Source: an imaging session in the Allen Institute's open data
# A perfect score from the random flicker of one cell in motor cortex

A mouse was asked to earn water by raising the activity of one cell in its motor cortex. It succeeded on all 246 completed trials, even as the task was made six times harder. That looks like expert control of a single neuron. Yet the chosen cell produced no more visible bursts than chance would, and it was no brighter when the mouse needed it than just after the reward. Random flicker in its light delivered the water, helped by a slow brightening of most of the cells.

The session therefore shows a piece of superficial motor cortex while reward arrives predictably and almost regardless of what the cortex does. The activity that can be seen is faint. Three of 21 cells give clear, brief flashes, one of them mostly in the seconds before the tongue reaches the spout. The tissue brightens slightly as water approaches, and several cells change course when it arrives. Larger than those two signals are the effects of the brain's own movement and of shifts in focus, which even create a convincing false "suppressed cell".

## The circuit and the task

The upper layers of motor cortex hold densely interconnected excitatory neurons and the inhibitory cells that regulate them. They combine sensory and long-range input and pass the result to deeper neurons that command movement. A brain-computer interface tests how flexible this network is by making one neuron, the conditioned cell, the only output that matters.

Other work shows that the network can meet this demand quickly. Daie and colleagues (2026 preprint, PMC12991118) found that conditioned neurons in layer 2/3 raised their average response 2.2-fold within 40 trials, while most of their neighbours changed little. Brief bursts drove the reward spout, and most of its travel came in the last second before reward. Local connections changed too, especially among neurons active before the trial began.

Here a six-month-old female mouse was imaged in primary motor cortex at a depth of 120 µm, near the top of layer 2/3. Twenty-one hand-picked sites were followed at 58 frames per second, for three minutes without a task and then for 48 minutes with one. I call them cells, although each site was about 20 µm across on the microscope's nominal scale and probably included surrounding fibres. The mouse carried the gene-editing enzyme Cas9, but the records name no edited gene, fluorescent indicator or cell type, and do not give her training history. I assume that the indicator reports calcium, and so indirectly spiking.

Each trial began with a tone and a spout 7 mm from its goal. Whenever the conditioned cell's brightness exceeded a threshold, the spout advanced at a speed set by the excess. If it arrived within 10 s, a lick released water. The command to the spout followed this one cell alone, apart from frequent brief stalls. After each reward came a 3 s pause, and then a wait until the cell's signal had stayed low for 0.2 s, which took a median of 2.1 s and once 36 s. Only then did the spout withdraw for the next trial. Trials therefore tended to start when the cell was dim and to end when it was bright.

## 1. The conditioned cell earned rewards without visible bursts

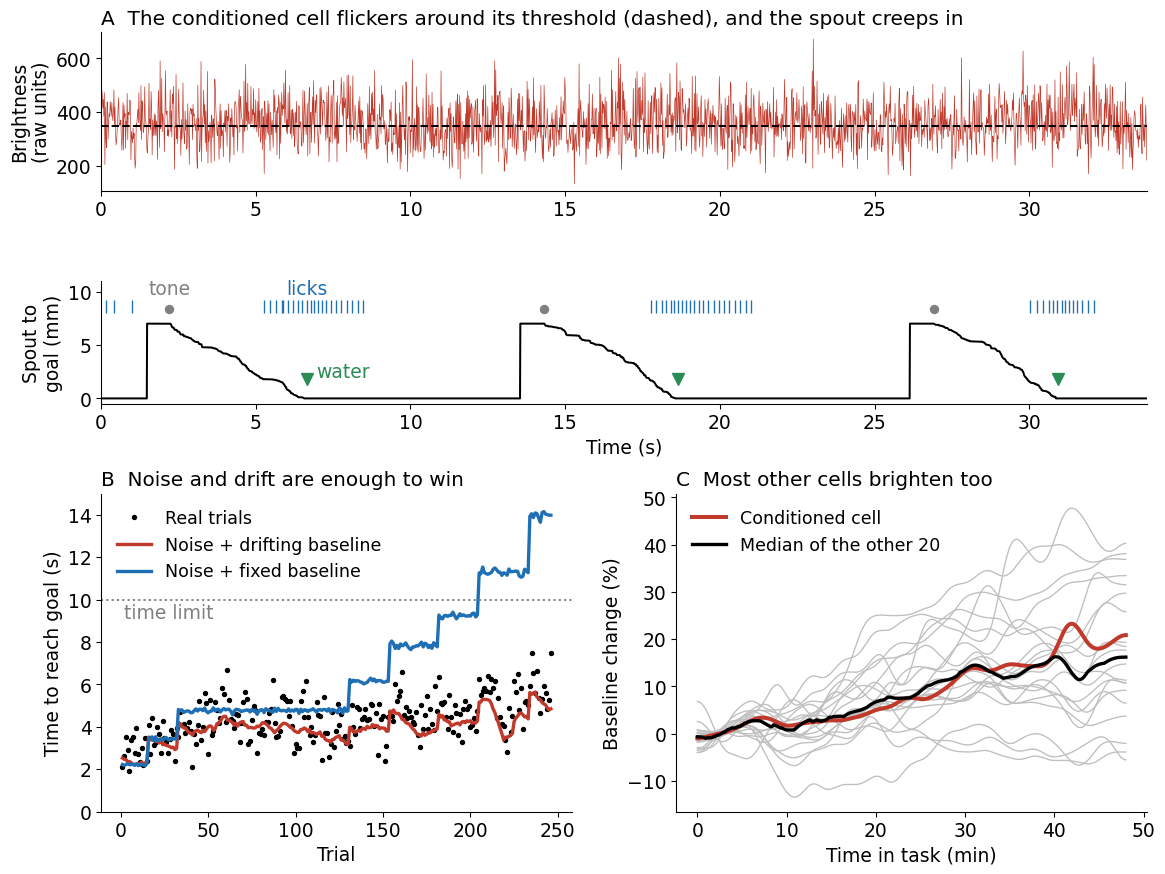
The conditioned cell was the dimmest of the 21. Its light fluctuated by about 21% from frame to frame, and 98% of the variance around its slow baseline was random flicker of the kind expected from counting few photons. The threshold sat almost exactly at the cell's starting average (panel A). Upward flickers pushed the spout forward, and downward flickers could not pull it back. The apparatus worked as a ratchet.

The spout accordingly crept in, taking a median of 4.4 s. It covered 24% of its journey in the final second, against 23% for a perfectly steady speed. A simulated cell with the same baseline and noise, and no activity at all, also won every trial, in a median of 4.0 s (panel B, red).

The real cell gained nothing from timing. Its signal took an average of 4.3 s to bring the spout in when counted from the tone, and 4.0 s when counted from random nearby moments. About a third of that lag follows from starting trials when the cell was dim, and movement of the image explains most of the rest. Likewise, the cell was 3.5% dimmer during trials than in the period 1 to 3 s after reward, a gap that shrank to about 1% once movement was allowed for.

Nothing here indicates that the circuit singled out this cell. It also had little reason to, because there was never a failure to correct. Small spiking responses could still be hidden beneath the noise.

## 2. A widespread brightening imitated learning

The experimenter made the task harder seven times, until a given excess of light moved the spout 6.3 times less. Trials lengthened only twofold, from 2.8 s at the easiest setting to 5.6 s at the hardest. Something was compensating.

That something was the conditioned cell's baseline, which rose 19% between the first and last five minutes. The share of frames above threshold went from 48% to 78%. Had the baseline stayed where it began, noise would have won only about 2% of the last 42 trials (panel B, blue). The mouse won them all.

The rise was not special to this cell. Eighteen of the 21 cells brightened, the other 20 changed by a median of 14%, and seven gained more than the conditioned cell (panel C). Changes ranged from a 5% loss to a 41% gain. Meanwhile the conditioned cell's small climb from the start to the end of each trial, 1.8% after allowing for movement, matched that of the typical cell, 1.7%. The rules for starting and ending trials account for about half of its climb, which shrank from over 2% in the first third of the session to under 1% in the last. Learning should have enlarged it.

A slow change of focus may explain why the cells differed, but not why most brightened. The microscope's depth reading shifted by about 3.5 µm, and the cells that such a shift favours gained the most (correlation of about 0.55). Yet a shift in that direction should have dimmed 18 of the 21 cells and barely affected the conditioned one. The cause of the common rise is unknown. It could be optical, or a gradual rise in resting calcium or in steady firing across the tissue. Even that would differ from the selective, trial-timed change reported in mice that learn this task.

## 3. Three cells flashed, one mostly before licking

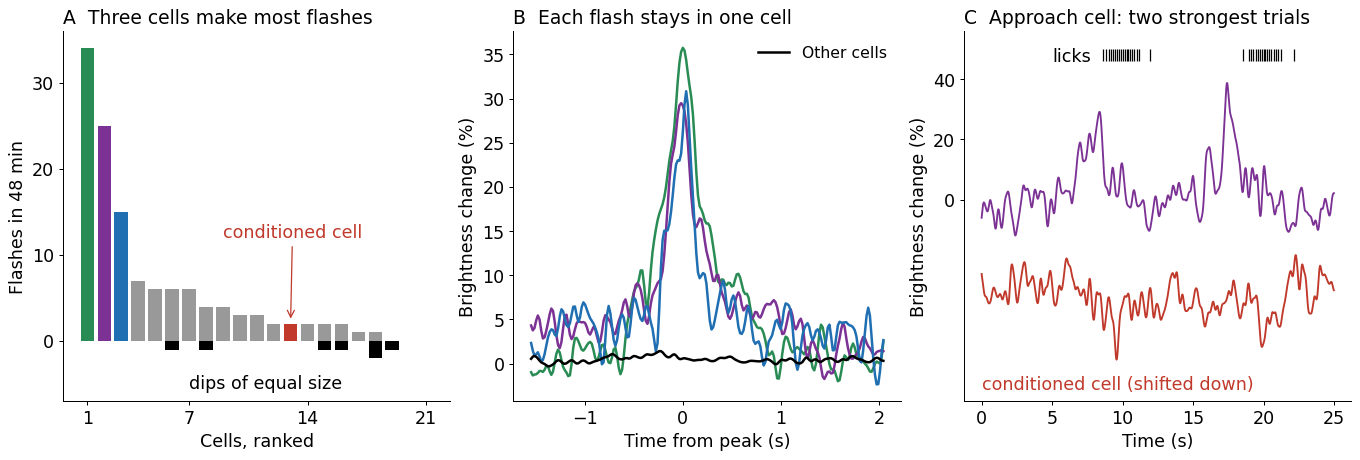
The tissue was not wholly quiet. Individual cells produced brief flashes, defined as rises of more than four times their usual fluctuation that neither the other cells nor image movement could explain. There were 125 flashes and only seven dips of equal size. With the frames in scrambled order, about 32 flashes appeared.

Three cells stood clearly above chance, with 34, 25 and 15 flashes and no dips (panel A). That is 0.3 to 0.7 flashes a minute. The conditioned cell had two, where chance gave 1.6. In the three active cells, the average flash peaked at 30 to 36% above baseline and lasted 0.2 to 0.4 s at half height, while the other cells changed by less than 1.5% (panel B). Noise inflates those peaks and narrows those widths. The likely source is a burst of spikes in one neuron, with smaller events lost in the flicker, so the rates are lower limits on activity.

One of the three could be called an approach cell. Sixteen of its 25 flashes fell between the tone and the first tongue contact, a period that made up 27% of the session (p < 0.001 against shifted timings). They came a median of 1.1 s before contact (panel C). The cell was selective but unreliable, flashing detectably in this period on only 15 of 246 trials. The most active cell also favoured that period, with 17 of 34 flashes, but most of those came earlier, within about a second of the tone.

These cells might take part in preparing the lick. They might equally respond to the tone, the advancing spout or an early movement of the body, and the next finding shows that such movement was under way.

## 4. The cortex began to move before the tongue landed

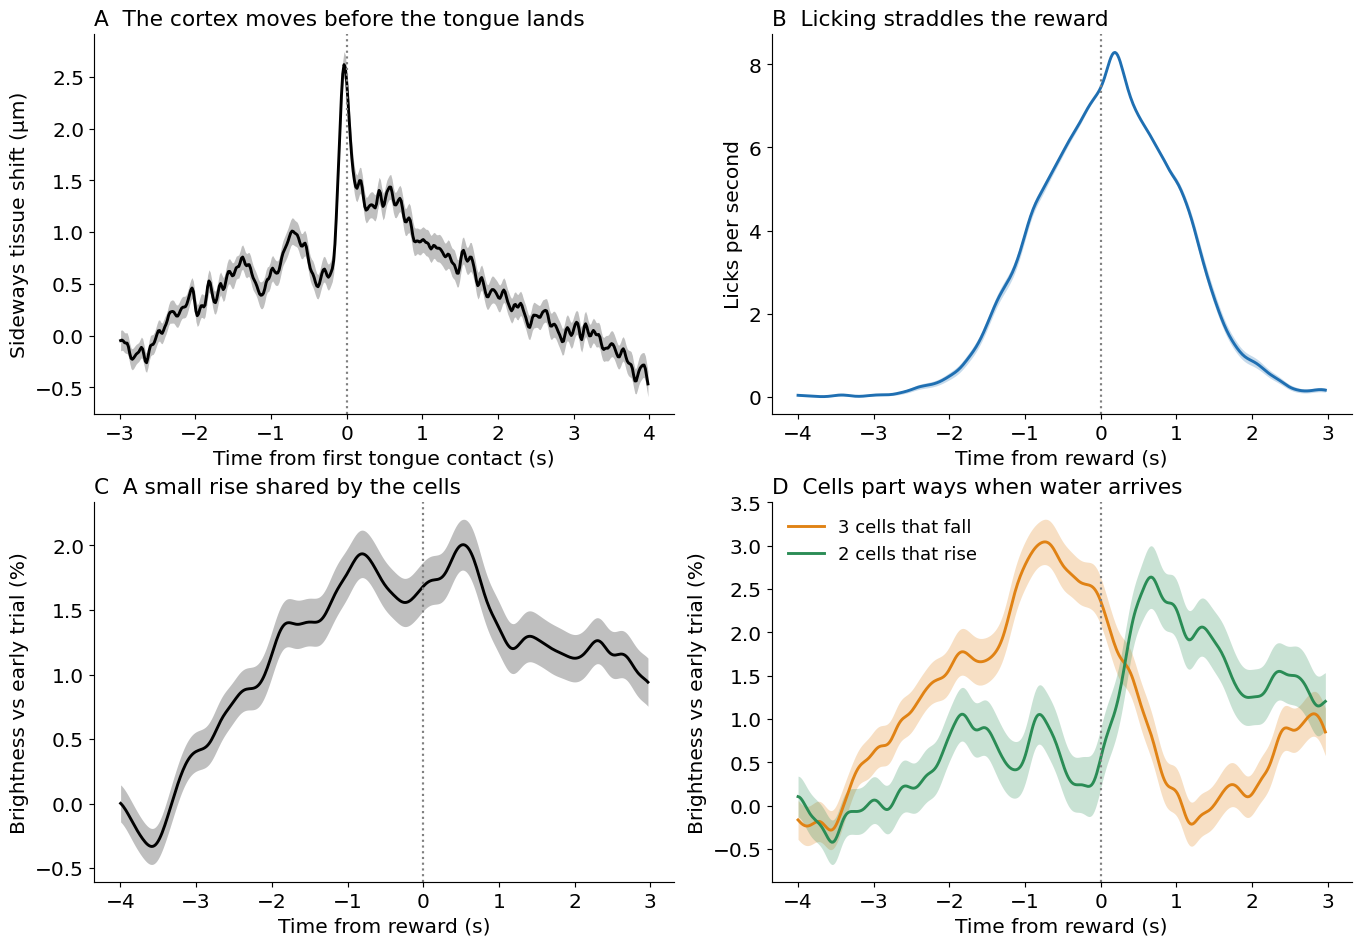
The mouse anticipated her reward. On 245 of 246 trials her tongue touched the spout before it reached the goal, a median of 1.3 s before the water and with 2.0 mm still to go. On slow trials the first contact came later but at about the same distance. She then licked through the delivery at about six licks a second (panel B). Only contacts were recorded, so earlier licks into the air would have been missed.

The brain itself reveals earlier action. A sideways shift brightens some cells and dims others, depending on how each sits within its measured patch. The microscope's automatic repositioning of those patches showed how sensitive each cell was, which makes the 21 cells together a gauge of tissue position.

By that gauge, the cortex had already slid about 0.6 µm at 1 to 1.5 s before first contact. It lurched to 2.6 µm just as the tongue landed, and settled back over roughly three seconds (panel A). Later licks each rocked it by about 0.7 µm. The pattern of brightening and dimming at first contact matched a pure sideways shift almost exactly (correlation 0.95), and the microscope's own coarser tracking agreed on the direction.

Jaw, tongue and postural muscles probably supply the force, with the large first lurch reflecting a long reach for a distant spout. This had a perverse result. The conditioned cell lost about 2% of its light per micrometre in that direction, so reaching for the water tended to slow its arrival.

## 5. A small shared signal rose as the reward approached

With movement allowed for, the cells shared a rise of 1.7 ± 0.2% (mean and standard error) in the two seconds around reward, compared with early in the trial (panel C). About a third of this comes from the task's rules, because mock trials that started and ended by the same rules at other moments gave 0.6%, though never much more than 1%. Twenty of the 21 cells showed the rise. The exception was the approach cell, whose activity came earlier. About half of it, 0.9%, was present 1 to 1.5 s before the first tongue contact.

If it is neural, a signal this uniform probably comes from the mesh of axons and dendrites around the cells, which pools the activity of many neurons. It may reflect growing arousal or motor drive as the spout nears. It starts together with the tissue movement, so it is not evidence of planning in a still animal, and some of it may be leftover movement. The uncorrected signals give the same 1.7%, but undoing only the microscope's repositioning, and leaving the brain's own movement in, gives less than 0.5%.

The rise weakened late in the session, from 2.0% in each of the first two thirds to about 1% in the last. The mouse also changed. Licks in the three seconds after reward fell from 12.1 in the first 50 trials to 8.1 in the last 50, while licks before reward held up, at 7.1 and 8.2. She kept seeking water but spent less time on each drop, as a less thirsty animal might. Satiety is only a guess for the fading cortical signal, however, because its size on a given trial was unrelated to the number of licks after that reward (correlation near zero).

## 6. Several cells changed course at reward, through activity or movement

The flat top of the shared signal hides a split. From the second before reward to the period 0.3 to 1.3 s after it, about half of the cells changed by 1% or more with movement allowed for. Among the five most consistent, three fell by 1.4 to 2.9% and two rose by 1.4 to 2.0% (panel D). The falling cells had built up during the approach and lost that rise within about a second of the water. The rising pair stayed low until it came. The conditioned cell did neither.

Licking rate hardly differed between the two periods, at 6.3 and 5.8 licks a second, so these cells were not simply following the number of licks. Each of the five changed in the same direction in the raw signal and under two different allowances for movement. Across all 21 cells, the pattern in the first half of the session predicted that in the second (correlation 0.78), although a habitual movement would repeat just as well.

One guess is that the local circuit passes from a group of cells engaged in reaching to a group engaged in consuming. This is the least secure finding. At reward the spout also stops, the licks probably change shape, and the tissue slides back by about 1 µm, a slide that explains most of the uncorrected pattern (correlation 0.79). Three of the five cells were the most sensitive of all to movement, one sideways and two in depth, and uneven deformation of the tissue could escape correction. With no unrewarded trials, a response to water cannot be separated from the movements of drinking.

## 7. The most strikingly suppressed cell was probably out of focus

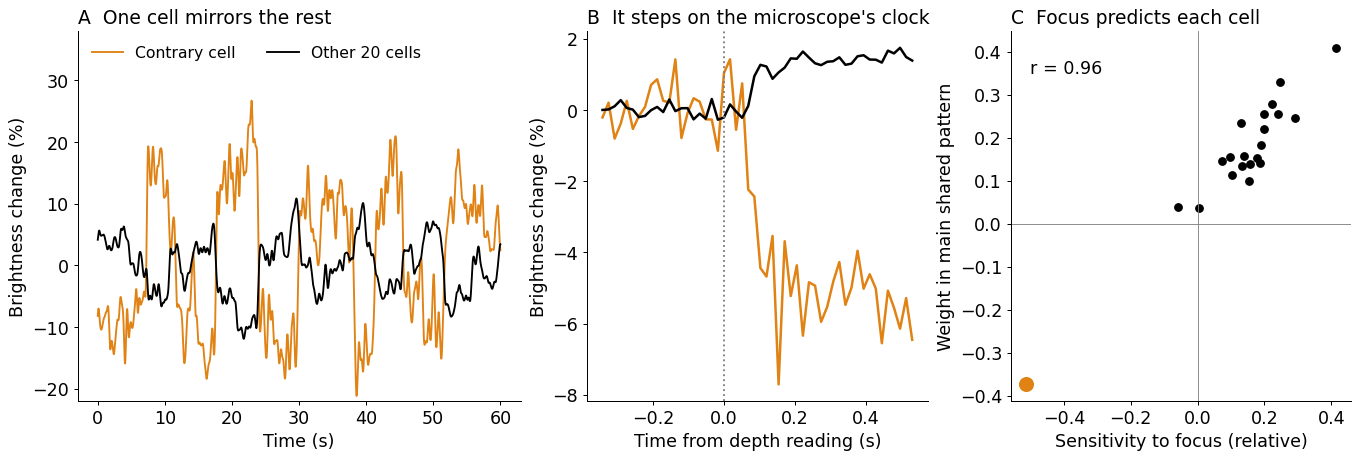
One cell seemed to oppose the whole network. It dimmed when the others brightened and brightened when they dimmed, with a correlation of −0.69 over the first half of the task (panel A). During a disturbance before the task, it fell 16% while the typical cell rose 11%. A neuron under strong inhibition from its neighbours would look like this.

Its timing points to another cause. About once a second the microscope measured the depth of the tissue, and roughly 0.1 s later the cells stepped to new brightnesses. After large depth errors in the first half of the task, the contrary cell moved 5.3% one way while the rest moved 1.4% the other (panel B). Over the whole task the steps averaged 2.6% and 0.9%. Neurons have no access to that clock. The microscope was evidently refocusing, and this cell probably lay on the opposite side of the focal plane from most of the others. Opposite changes caused by a shift in focus are also known from imaging of synapses in running mice (Journal of Physiology, 2020, PMC7318612).

Each cell's sensitivity to these steps predicted its part in the strongest shared fluctuation of the session (correlation 0.96, panel C). As the contrary cell brightened by 41% over the task, perhaps partly by drifting into focus, its opposition faded to a correlation of −0.13 in the last quarter. It is also one of the three cells that fall at reward, but that change is far smaller than these swings.

Altogether, 67 to 78% of the second-to-second variance that was not random flicker followed the patterns of sideways movement and focus. That may include some real activity with a similar pattern. Even so, the correlations among these cells say little about how they are wired.

## What this cortex did and did not show

In this one session, a mouse anticipated a dependable reward, her cortex shifted by a few micrometres as she reached for it, and a few cells gave sparse flashes. Weaker evidence, not fully separable from movement, points to a broad rise in activity during the approach and a change in which cells are active once drinking starts. There was no sign that the conditioned cell came under her control.

Why the cells were so faint is unknown. Weak indicator expression, dim illumination, a cell type that fires steadily rather than in bursts, or a gene edit could each contribute. The session says nothing against this circuit's ability to learn. My guess is that it was never given the means. To strengthen the inputs to one neuron, a circuit needs rewards that depend on that neuron's firing, and here the water came either way.

